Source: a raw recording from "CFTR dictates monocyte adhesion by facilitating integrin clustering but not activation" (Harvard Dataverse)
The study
The authors ask how the chloride channel CFTR, mutated in cystic fibrosis, affects monocyte adhesion and integrins. The flow-chamber recordings cover three experiment days, with or without the chemokine CCL2 and with 0, 10 or 50 µM CFTR inhibitor.

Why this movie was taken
It is one of many short 'Adherence' fields; the name is that of the assay, not a description of each cell. The monocytes' source is not recorded here (other folders use human blood monocytes). The run is labelled '5P10I10CCL2'; the paper describes a P-selectin and ICAM-1 coating. Inhibitor compound and timing, shear stress and time since flow began are unknown. No addition during the movie is recorded. Single transmitted-light view with DIC-like relief, no fluorescence; integrins cannot be seen. Dark bands at top and bottom appear to be channel walls. Flow is right to left (inferred). 512 x 512 px, about 0.97 µm per pixel (inferred); 30 raw frames, 0.1 s apart (inferred), 0 to 2.9 s, without registration or shading correction. Cell density differs between fields.

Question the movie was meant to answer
With CCL2 and 50 µM CFTR inhibitor, which monocytes stay in place and which move under flow during the recording?

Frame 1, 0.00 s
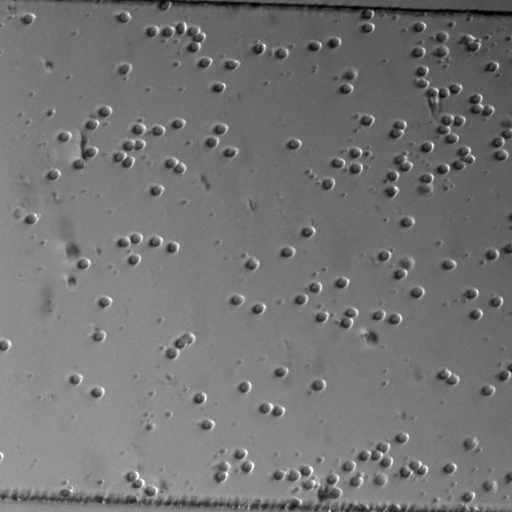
Monocytes are being held, or carried past, on a substitute for inflamed vessel wall. The paper's coating pairs P-selectin, which binds PSGL-1 through fast, short-lived bonds that let a cell roll, with ICAM-1, the ligand for the β2 integrins LFA-1 and Mac-1. In other work, CCL2 signals through CCR2 within seconds to shift integrins toward high affinity, turning rolling into arrest against the drag of flow. CFTR, a chloride channel, may influence that step, so blocking it with 50 µM inhibitor in the presence of CCL2 tests whether cells still hold.

At the start, well over a hundred monocytes lie between the channel walls, most sharply focused in one plane, as expected for cells on or very near the coated floor. They are compact and round, roughly 11–12 µm across, with no obvious spreading or flattened lamellipodia, so none has clearly moved beyond rolling or early arrest. Many sit in pairs or short strings, perhaps because captured cells help catch others downstream. A few blurred cells, including one beside a sharp neighbour, probably lie above the floor and are the likeliest to be swept along. The much smaller particles could be platelets or debris. One frame cannot separate arrested from slowly rolling cells; displacement will.

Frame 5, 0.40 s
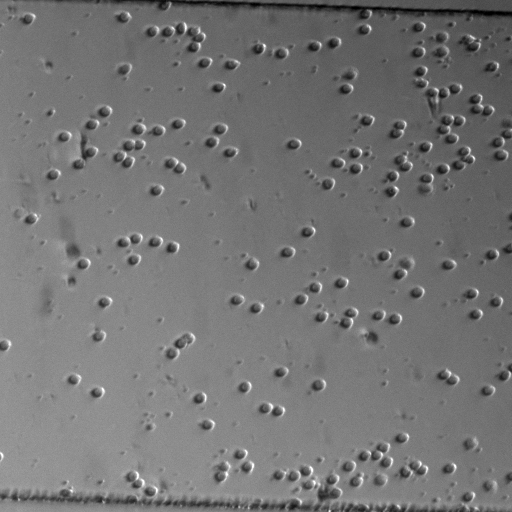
Most monocytes hold against the flow, while a small minority creep downstream as if rolling on short-lived bonds. Nearly all keep their positions to within about a micrometre. Among the movers, a monocyte near the upper wall advances roughly 3–4 µm and its neighbour at the wall about 2 µm; one cell of a mid-channel pair and a lone cell downstream each shift by 1–2 µm. That is about 4–9 µm/s if the inferred timing and scale are right, probably far slower than free transport, so P-selectin–PSGL-1 bonds are the likely brake, breaking at the trailing edge as new ones form in front.

The still cells could be held by activated β2 integrins on ICAM-1, but a rolling cell can also pause this long, so 0.4 s does not establish firm arrest. The blurred cells I expected to be swept along also stayed put, so they are not drifting freely and may be attached out of focus. With one condition, CFTR's influence cannot be judged.

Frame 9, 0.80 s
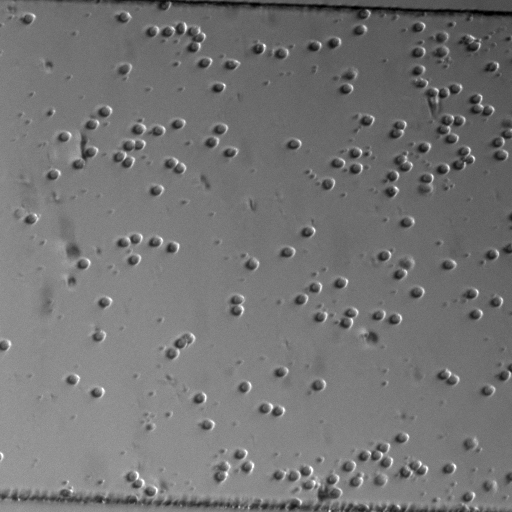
One mid-channel monocyte loses its hold and travels about 19 µm downstream in bursts, showing that a cell that looks held can let go within a fraction of a second. It covers roughly 6 µm, then 3.5, then 6.5, then 3 in successive tenths of a second, and smears along its path in the two faster steps. Such uneven movement fits a few P-selectin–PSGL-1 bonds giving way and new ones catching the cell again; in neutrophils rolling on P-selectin, the breaking of a single load-bearing tether likewise makes the cell jump forward (PMC4928115). Brief detachment and recapture by the surface would look similar. The cell now sits beside a stationary neighbour, which may help slow it, though whether it stays is unknown.

The monocyte near the upper wall keeps creeping at about 11 µm/s and its wall-side neighbour more slowly, supporting sustained rolling. Three or four others shift by 1–2.5 µm. Almost all remaining cells, including the blurred ones, stay put and round. Their hold has now lasted 0.8 s, consistent with integrin-mediated arrest but not proof of it.

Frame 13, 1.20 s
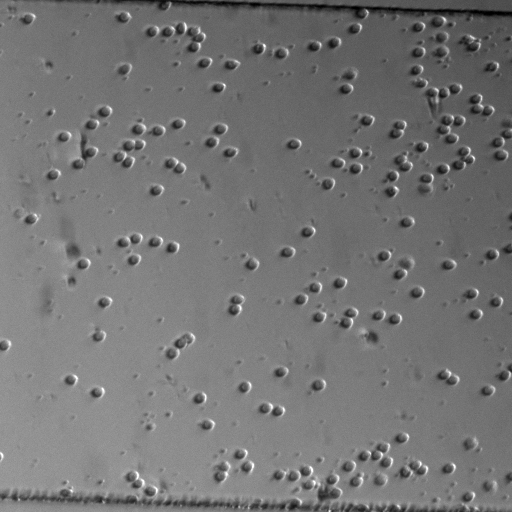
A new monocyte joins the coated surface, so P-selectin can still catch cells from the stream while others are already held. At 1.0 s it is a faint streak just under the upper wall, at least 70 µm long and entering from upstream; by 1.1 s it is a compact cell beside two blurred cells that stay put, and it then drifts only about 2 µm by 1.2 s. It was therefore carried in by the flow, too fast to be recorded as a cell, and braked within about a tenth of a second. Sudden braking like this is what PSGL-1 tethering would produce, perhaps helped by the cells already there; whether integrins will then arrest it is unknown.

The established roller near that wall advances another 5 µm or so, about 12 µm/s. The cell that slipped earlier, now the lower member of a mid-channel pair, creeps only about 2 µm past its stationary neighbour, so its recapture has held so far. A few others creep about 2 µm, while most monocytes remain fixed and round.

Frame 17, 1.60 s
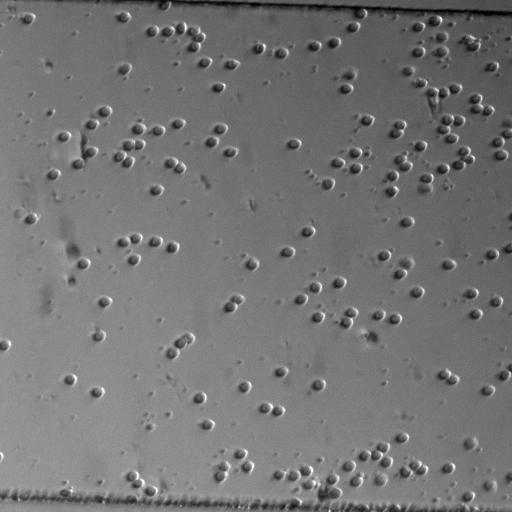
A second monocyte now loses its grip, so the hold can fail abruptly in this condition, although most cells keep it. Lying a short way in from the upper wall, this cell creeps only about 2 µm in 0.3 s, then jumps roughly 6–7 µm and blurs in the last tenth. Its remaining PSGL-1 bonds probably broke faster than new ones formed, and any β2 integrins engaged were too few or too weak to hold it. Whether the surface recaptures it is not yet visible.

The newcomer under the wall drifts about 3 µm, slow enough to suggest it is tethered but not arrested. The established roller slows to about 2 µm over the interval; stronger adhesion or an ordinary pause could explain this. The mid-channel cell that slipped earlier moves about 5 µm obliquely around its neighbour, which stays put. Coming to rest beside a held cell therefore did not arrest it; it still rolls on its own bonds, steered past the obstacle. Most others, including the blurred cells, remain round and fixed, now for 1.6 s.

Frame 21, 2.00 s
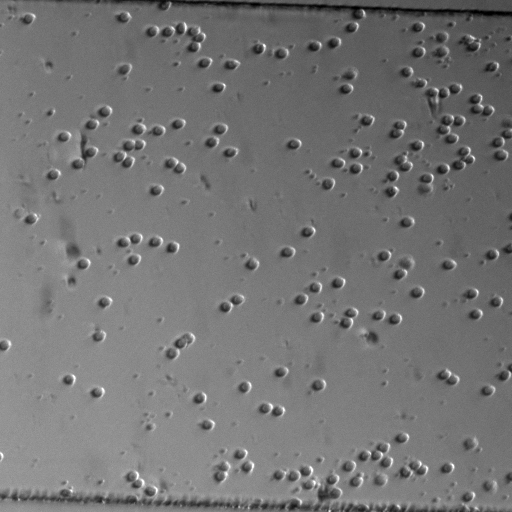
The newcomer under the upper wall loses its tether and returns to the stream, so P-selectin captured it without leading to arrest. At 1.7 s it is still a compact cell; at 1.8 s only a streak is left, starting where the cell had been, and the streak advances downstream by about 105 µm per tenth of a second, past the roller. A stay of about 0.7 s, with only slow drift, suggests a few PSGL-1 bonds that broke before integrins could take the load. Its freed speed, about 1 mm/s, is some hundred times that of the rollers, which shows how strongly their bonds brake them. A fainter streak near the lower wall, probably another unattached cell or particle farther off the floor, passes at nearly 3 mm/s without being caught.

The cell that jumped just before 1.6 s has been recaptured: it sharpens again and advances only about 2 µm. The mid-channel cell that slipped earlier creeps another 4 µm or so, slowing as it separates from its stationary neighbour. Another monocyte upstream moves about 3 µm, fastest between 1.7 and 1.9 s. The established roller remains nearly paused while its wall-side neighbour creeps about 2 µm.

Most other cells stay round and fixed, now for 2 s, strengthening the case for arrest.

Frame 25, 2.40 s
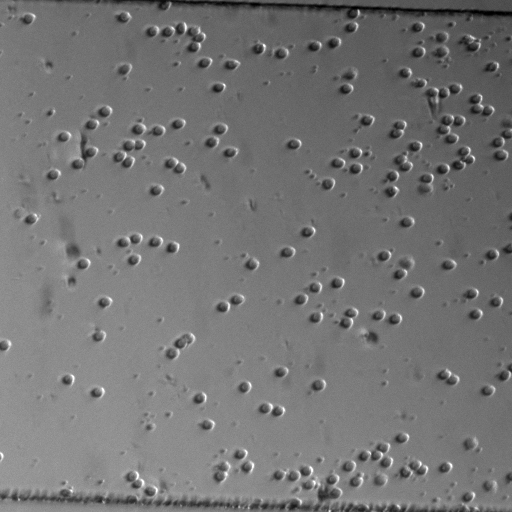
Rolling and pausing now change places among the few mobile monocytes, while the adherent majority holds. At the upper wall, the wall-side cell advances about 5 µm, most of it in a sudden step between 2.2 and 2.3 s, and nearly draws level with the established roller, which moves less than 1 µm. Flow should be weaker beside the wall, so drag alone does not easily explain the reversal. More likely the roller has gained bonds, possibly including β2 integrin–ICAM-1, while its neighbour keeps only a few PSGL-1 bonds. The roller's pause, now about 0.8 s, looks more like a transition toward arrest but could still end.

The mid-channel cell that slipped earlier creeps a further 3 µm or so, slower than before, while its neighbour stays fixed. A monocyte near the lower wall advances about 2 µm, faster than before. The cell recaptured after 1.6 s moves only about 1 µm.

No held cell leaves the surface and no new one is caught. The newcomer that broke free earlier is still being carried along the upper wall as a streak, at about 1 mm/s, and reaches the downstream edge of the field by 2.2 s without being recaptured. Most others remain round and fixed at 2.4 s, so adhesion persists under these conditions.

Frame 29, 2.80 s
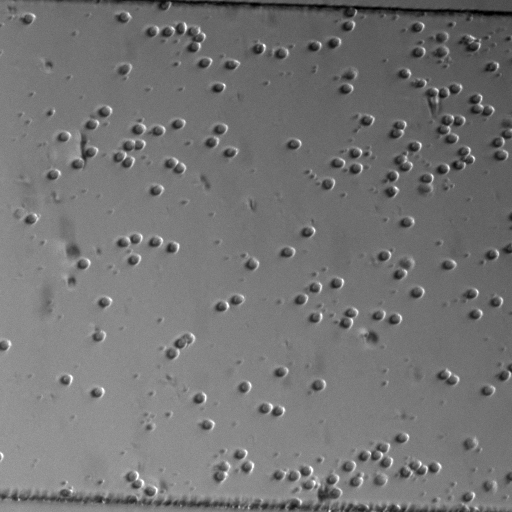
A monocyte near the lower wall, the one that crept about 2 µm in the last interval, breaks loose and is caught again almost at once. It barely moves until 2.5 s, travels about 7 µm in the next tenth and 2 µm in the one after, then nearly stops against a small cluster just downstream. Such an abrupt release fits the failure of a few remaining PSGL-1 bonds. Fresh P-selectin bonds could have stopped it, but halting right at held cells suggests that they block or catch it, one way strings of cells could grow.

The established roller near the upper wall moves again, by about 3 µm, as does its wall-side neighbour. Its pause was therefore not stable arrest, weakening my earlier suggestion of added integrin bonds. The mid-channel cell that slipped earlier slows further, to about 1 µm, and a lone downstream cell creeps about 2 µm.

Nearly all other monocytes remain fixed and round through 2.8 s, so most adhesion holds despite the inhibitor, though integrin engagement remains an inference.

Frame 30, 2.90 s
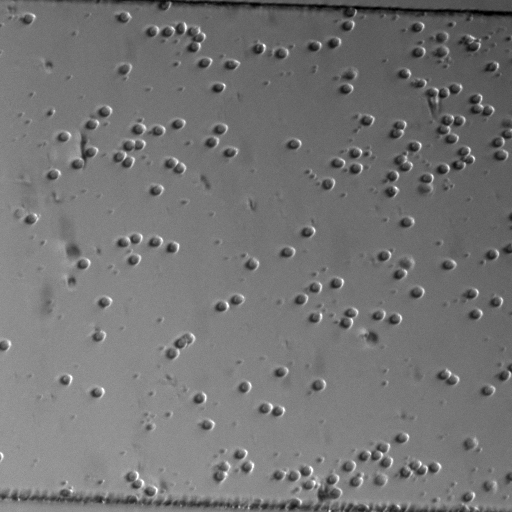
No monocyte visibly gains or loses its hold in this last tenth of a second. Even the usual movers, the roller near the upper wall and its wall-side neighbour, shift by no more than about a micrometre, too little to tell rolling from a pause. The cell caught against the cluster near the lower wall stays there, so its recapture has lasted about 0.3 s.

Over the whole recording, most monocytes stay in place and round with CCL2 and 50 µM inhibitor, while a few creep, slip and are caught again, and one newcomer is lost. The stop-and-go movement fits P-selectin–PSGL-1 bonds breaking and re-forming. Holding for 2.9 s makes β2 integrin–ICAM-1 arrest plausible in the majority, but long selectin-mediated pauses remain possible. Adhesion therefore persists in this condition; whether CFTR inhibition strengthens or weakens it needs the matched fields without inhibitor.

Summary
Monocytes caught on P-selectin and ICAM-1 resist flow through two bond systems. In other work, PSGL-1–P-selectin bonds form and break quickly, giving rolling, while CCL2-activated β2 integrins lock onto ICAM-1. Of well over a hundred monocytes, nearly all stay round and in place from 0 to 2.9 s. Nine shift by more than roughly 4 µm. At the upper wall a roller covers about 19 µm and its neighbour about 16 µm, with pauses. One mid-channel cell slips about 19 µm between 0.4 and 0.8 s, stops beside a stationary cell, then creeps around it, covering about 36 µm in all. Another cell jumps just before 1.6 s, then brakes. A newcomer streaks in at 1.0 s, is tethered from 1.1 to 1.7 s, and at 1.8 s is swept away at about 1 mm/s. Near the lower wall, a cell slips at 2.5–2.7 s and stops against held cells.

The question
The movie answers this clearly for position, partly for mechanism. Comparing 0.00 with 2.90 s, the great majority, including the blurred cells, move less than 1 µm. The movers are the two cells at the upper wall, two farther in on the upstream side, the mid-channel slipper, two slow creepers upstream of it, a lone creeper far downstream and the late slipper near the lower wall, plus the transient newcomer. Frames at 0.80, 1.60 and 2.70 s separate creeping from sudden slips, and the newcomer's escape shows that unbound cells travel about a hundred times faster than rollers. Mobile cells (over 4 µm) are about 5% here, about 9% and 25% in two other fields of this condition, and about 40% in two fields without CCL2 or inhibitor. That fits CCL2 promoting arrest, but fields vary, perfusion times are unknown, and CFTR's effect still needs CCL2 fields without inhibitor. Holding for 2.9 s does not prove integrin arrest.

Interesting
1. Slipping cells slow after recapture: the mid-channel cell covers about 7 µm from 1.6 to 2.4 s but under 2 µm in the last half second, and the cell that jumped before 1.6 s also slows. Integrin bonds may be accumulating; in neutrophils, P-selectin binding activates β2 integrins locally within a fraction of a second (PMC9692129). More P-selectin bonds or chance would look the same. Low confidence; longer recordings with β2-blocking antibody or ICAM-1 omitted would test it.

2. Two slips end beside held cells. Neighbours may obstruct, shelter or bind moving cells, helping strings form. The stops are clear, the cause uncertain, since the mid-channel cell later moved on. Compare stopping near and far from neighbours with randomised positions, and block PSGL-1 or L-selectin.

3. The lone downstream monocyte creeps about 10 µm at a fairly steady 3 µm/s, unlike the slippers. It may roll on many bonds or on partly activated integrins, as in neutrophil slow rolling. The motion is well supported, the mechanism a guess; P-selectin-only coatings and activation-reporting integrin antibodies could distinguish these.

